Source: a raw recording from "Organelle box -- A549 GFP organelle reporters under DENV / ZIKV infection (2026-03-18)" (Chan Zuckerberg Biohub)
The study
Live A549 human lung adenocarcinoma cells, each well carrying one GFP-tagged organelle marker (MAP4, TOMM70, VPS35, ATG101, ATP1B3 or RAB11A), were imaged in 3D every 6 hours on a spinning-disk confocal, in two uninfected wells, one dengue-infected well and one Zika-infected well per marker. The collection lets organelle markers and cell appearance be compared with and without infection.

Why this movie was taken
It is one uninfected control field, from well B5, one of 16 control fields with this marker (9 dengue, 8 Zika). Left: GFP-tagged ATP1B3, a plasma membrane marker, as a maximum projection that may not span the full cell depth (gamma 0.7; brightest parts can saturate). Right: label-free phase, one plane, reconstructed from brightfield. Scale 0.353 µm per pixel. Only 4 frames, at 0, 6, 12 and 18 h after the first; cells can move, divide or detach unseen between them. There is no correction for bleaching, drift or focus. Fields of one well may overlap and are not independent replicates. The field was not chosen for what it shows and may be uneventful.

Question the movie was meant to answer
Without virus, how do the ATP1B3 signal and the number, shape and arrangement of the cells compare across the four time points, as a baseline for the infected wells?

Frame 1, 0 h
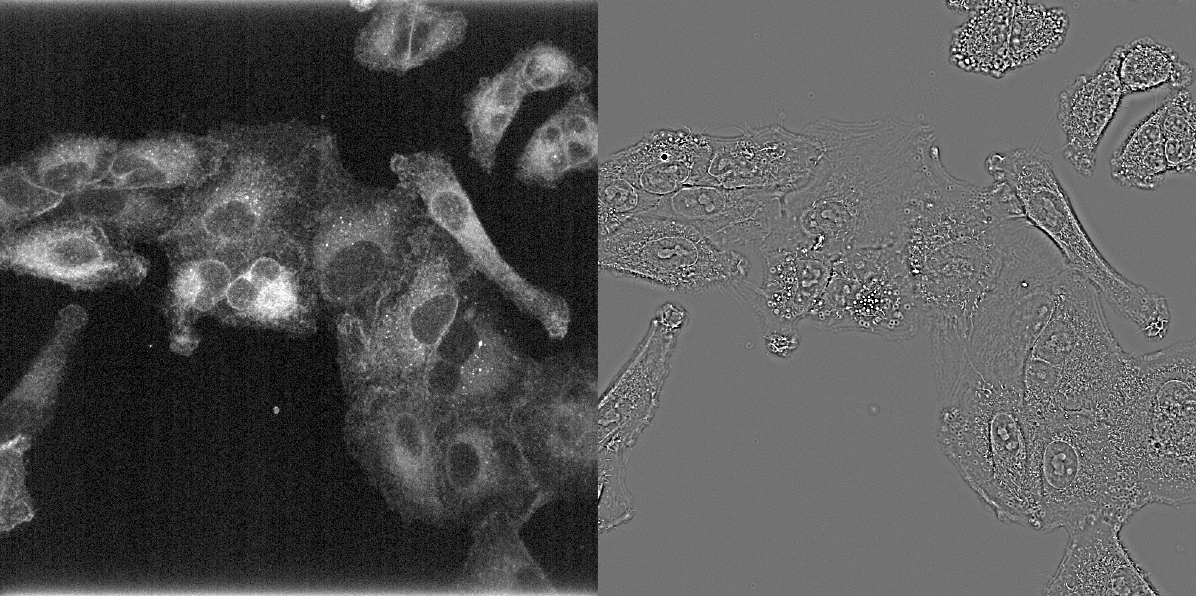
These uninfected A549 cells, a lung adenocarcinoma line, carry tagged ATP1B3, the β3 subunit of the Na⁺/K⁺-ATPase. From other work, only assembled α-β pump complexes leave the ER for the Golgi and cell surface, and unassembled subunits are held back and degraded [PMC8192048]; at the surface the pump exports three Na⁺ for every two K⁺ imported. The series asks how much this distribution and the cell population vary without virus, as a baseline for dengue and Zika, which remodel ER membranes [PMC8041242].

The culture is subconfluent: about two dozen cells, some cut by the field edge, cover a little over half of the field as a loose, branching epithelial island and smaller groups beside bare substrate. Broad, thin cells with fine protrusive margins lie next to spindle-shaped and compact ones, and none is clearly in mitosis. ATP1B3 marks some cell-cell borders sharply, where two membranes meet edge-on, but much of it is inside: haze and rims around dark nuclei suggest an ER and nuclear-envelope pool, and puncta are probably Golgi-derived or endosomal carriers. Brightness differs between cells, through expression or thickness. Two compact, granular cells in the island are brightest, each containing paired round, ATP1B3-rimmed dark compartments, probably two nuclei or one lobed nucleus, though vacuoles are possible. Paired compartments also occur in the separate small groups. Such oddities already exist without infection.

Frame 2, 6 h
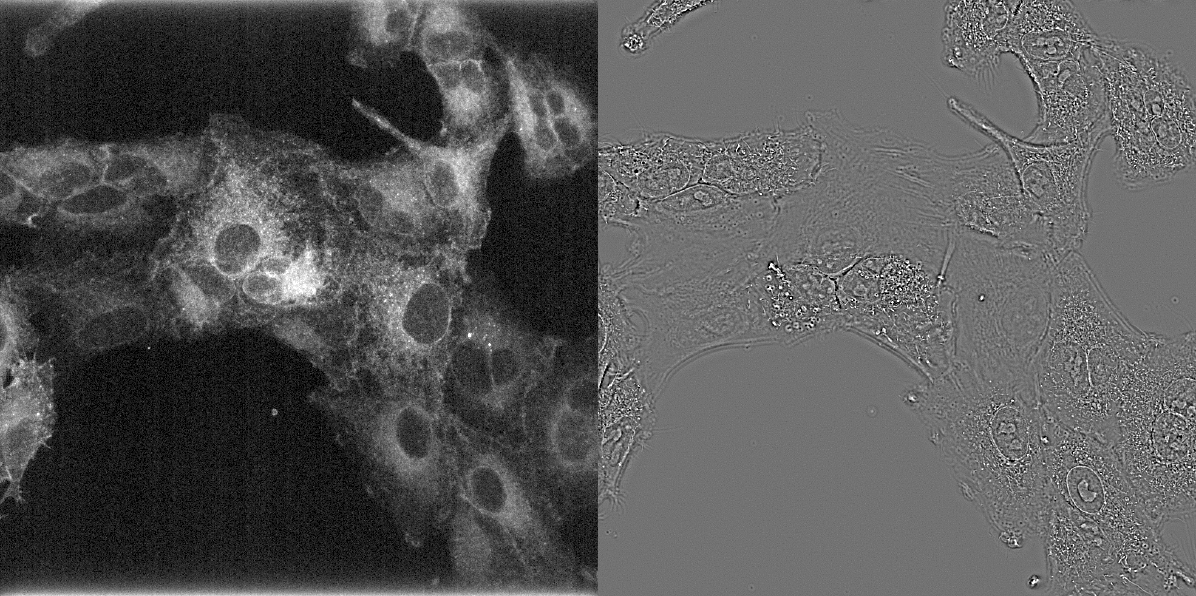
The uninfected cells are spreading and rearranging, knitting separate groups into a more continuous sheet, so that cell cover rises from a little over half of the field to about 60%. The spindle cell beside the island, if correctly matched across the gap, has lost its long arm and become a branched cell touching the upper cluster, while its nucleus has shifted only about 7 µm. A new thin process now reaches over bare substrate on the side opposite the lost arm, its tip about 45 µm from the nucleus, so the cell has exchanged one protrusion for another, probably through Rac-dependent actin assembly and myosin contraction. On the island's lower left, a broad, faint cell spans a gap with a smooth concave edge, as expected of a margin under tension between adhesions. The thick, ATP1B3-rich tapered cell that lay along the arm beside this gap is no longer recognisable there; it may have flattened into the faint cell or left the field.

ATP1B3 keeps its mixed pattern of sharp borders, perinuclear haze and puncta. The large central cell shows a perinuclear pool nearly twice as strong, through more expression or changed thickness. One compact cell stays brightest; its paired compartments persist, which favours nuclei without excluding vacuoles, while its partner is dimmer. No cell is rounded in mitosis, but divisions or arrivals between frames could be missed.

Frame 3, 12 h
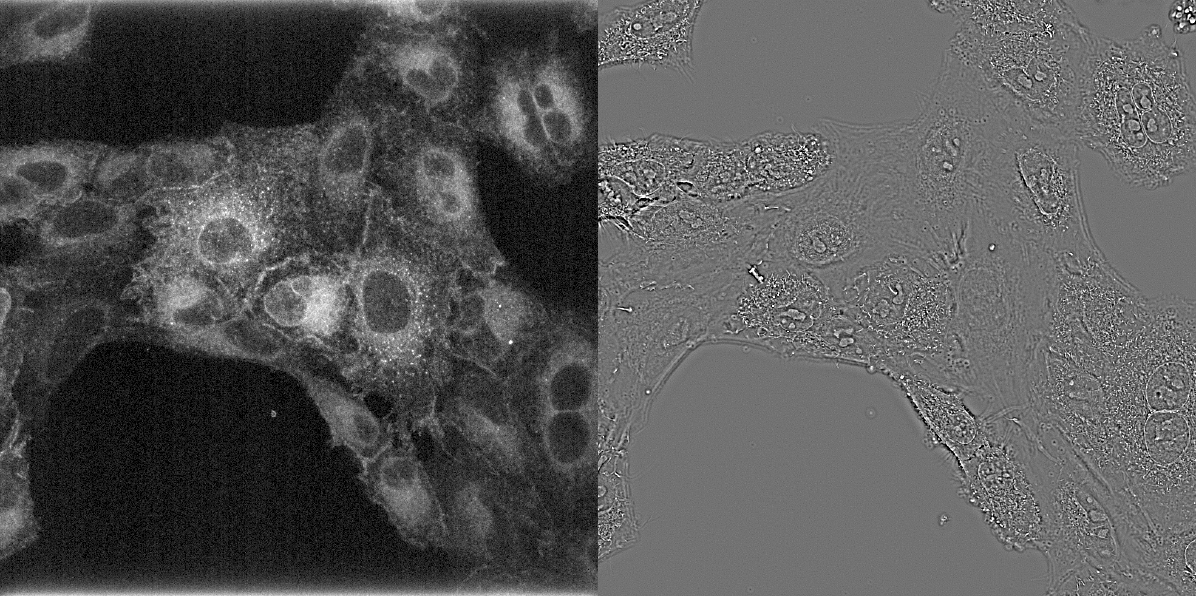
The uninfected sheet keeps closing its internal gaps, and cell cover reaches about two thirds of the field. The long process reaching into bare substrate is gone, and thin, spread cytoplasm fills the notch between island and upper cluster, probably through lamellipodial advance with retraction of the old process. At the upper cluster's edge, two tightly apposed cells share a straight ATP1B3 border with what look like two nuclei on each side; thin cytoplasm from the sheet still reaches their inner flank, while their outer sides face bare substrate. Another cell at the field's edge holds two large round nuclei pressed flat against each other. Nucleolus-like bodies inside these compartments favour nuclei over vacuoles, so binucleate cells, perhaps from failed cytokinesis, belong to this uninfected population. The smooth concave margin persists, consistent with sustained tension. Below it, two compact, granular cells lie where a broad cell had been; an unseen division could explain them, but so could migration or contraction.

ATP1B3 puncta stand out more around the nuclei of two broad central cells, a modest increase that could mean more carriers or endosomes, though focus could contribute. A new ATP1B3-lined border partly encircles the brightest compact cell as its nucleus moves from about 16 to 29 µm from its large neighbour's. Its paired compartments have become one large and one small, tightly apposed, suggesting a lobed or multiple nucleus without settling it. No mitotic cell is clear; a rounded, vesicle-packed cell at the field's upper edge looks more like a dying or loosely attached one.

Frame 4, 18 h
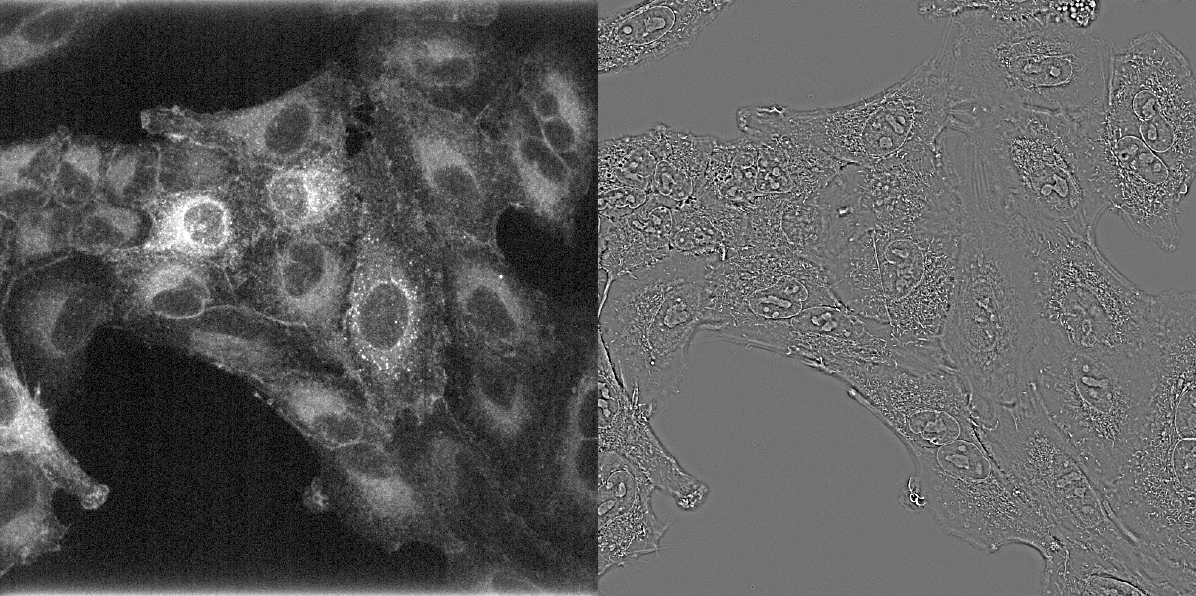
The uninfected sheet is becoming more crowded and still reshaping. The left arm, where a few broader cells lay at 12 h, is now packed with small cells whose contacts carry fine ATP1B3 borders. Unseen division, probably with some inward migration, would explain this. The two compact cells below the concave margin have flattened and stay side by side, as sisters re-spreading after mitosis would, although no mitosis was captured.

Motility also continues. A cell on the upper margin has put a blunt process over bare substrate, and another reaches out at lower left, while the concave margin persists.

ATP1B3 is redistributed among cells rather than uniformly changed. Two cells with smaller, round nuclei now show the strongest perinuclear signal; they could be daughters of the broad central cell. The formerly brightest compact cell, if correctly matched, has dimmed, but its neighbour keeps its perinuclear puncta. Bright ER-like pools, puncta and multilobed or multiple nuclei therefore all vary without virus, and none alone would indicate infection.

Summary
ATP1B3 is the β3 subunit of the Na⁺/K⁺-ATPase. From other work, β subunits help the pump leave the ER and reach the surface [PMC8192048], where it maintains the ion gradients that set cell volume and membrane potential. In these uninfected A549 cells, the tagged protein lies both at cell-cell borders and in perinuclear ER-like pools and puncta throughout.

At 0 h the cells formed a loose island with separate groups and bare substrate between them. By 6 h they had spread and joined, a spindle cell had exchanged its long arm for a new process on the other side, and a concave free edge spanned a gap, probably under actomyosin tension. At 12 h thin cytoplasm filled another notch, and puncta stood out more around two broad central nuclei. By 18 h small cells crowded the left arm, and two smaller cells with bright perinuclear ATP1B3 lay where one broad cell had been. Proliferation probably contributed, but no mitosis was captured, so migration could also explain part of the increase. The epithelium therefore became denser while individual cells kept moving and reshaping.

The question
This movie answers it partly. The uninfected cells rise from about two dozen to about thirty, counted approximately by nuclei and outlines, with cells crossing the field edges, and they cover about 55% of the field at 0 h and about 75% at 18 h. They change from an open island with spindle-shaped and isolated cells (0 h) to a joined sheet (6 and 12 h) that is locally crowded (18 h), although bare substrate remains.

ATP1B3 keeps its mixed border, perinuclear and punctate pattern, but the brightest cells change: one compact cell leads from 0 to 12 h, two small round-nucleus cells at 18 h. Mean signal over cell-covered area stays within about 10% with no steady trend, and it was similarly steady in two other control fields, one from the same well. Thickness, focus, bleaching and saturation still prevent firm quantification of single cells. One field cannot establish the baseline's range, and this movie contains no infected cells.

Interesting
1. Multinucleate cells seem to be part of the uninfected baseline. Near the upper right edge two tightly apposed cells, divided by a straight ATP1B3 border, show what look like two nuclei each at 6 and 12 h, and at least one already has paired compartments at 0 h. A cell at the right edge holds two round nuclei pressed flat together at 12 and 18 h. Nucleolus-like bodies inside favour nuclei over vacuoles. Failed cytokinesis or fusion could produce this. Confidence is moderate to high that they are nuclei, low for the origin. Test: image a DNA dye and a membrane marker every few minutes.

2. Two neighbouring cells share strong perinuclear ATP1B3 at 18 h, where one broad, bright cell lay at 12 h. They could be sisters inheriting a similar expression level, or reloading the ER after division. Confidence is low, because the division was unseen. Test: lineage tracking with H2B, plus a pulse-chase of tagged ATP1B3.

3. The broad central cell keeps a ring of ATP1B3 puncta from 12 to 18 h, while many neighbours show few. It could hold a larger recycling, Golgi or lysosomal pool. The persistence is fairly certain, but the compartment's identity is not. Test: co-label RAB11A, GM130 and LAMP1, and follow surface-labelled ATP1B3 during uptake.

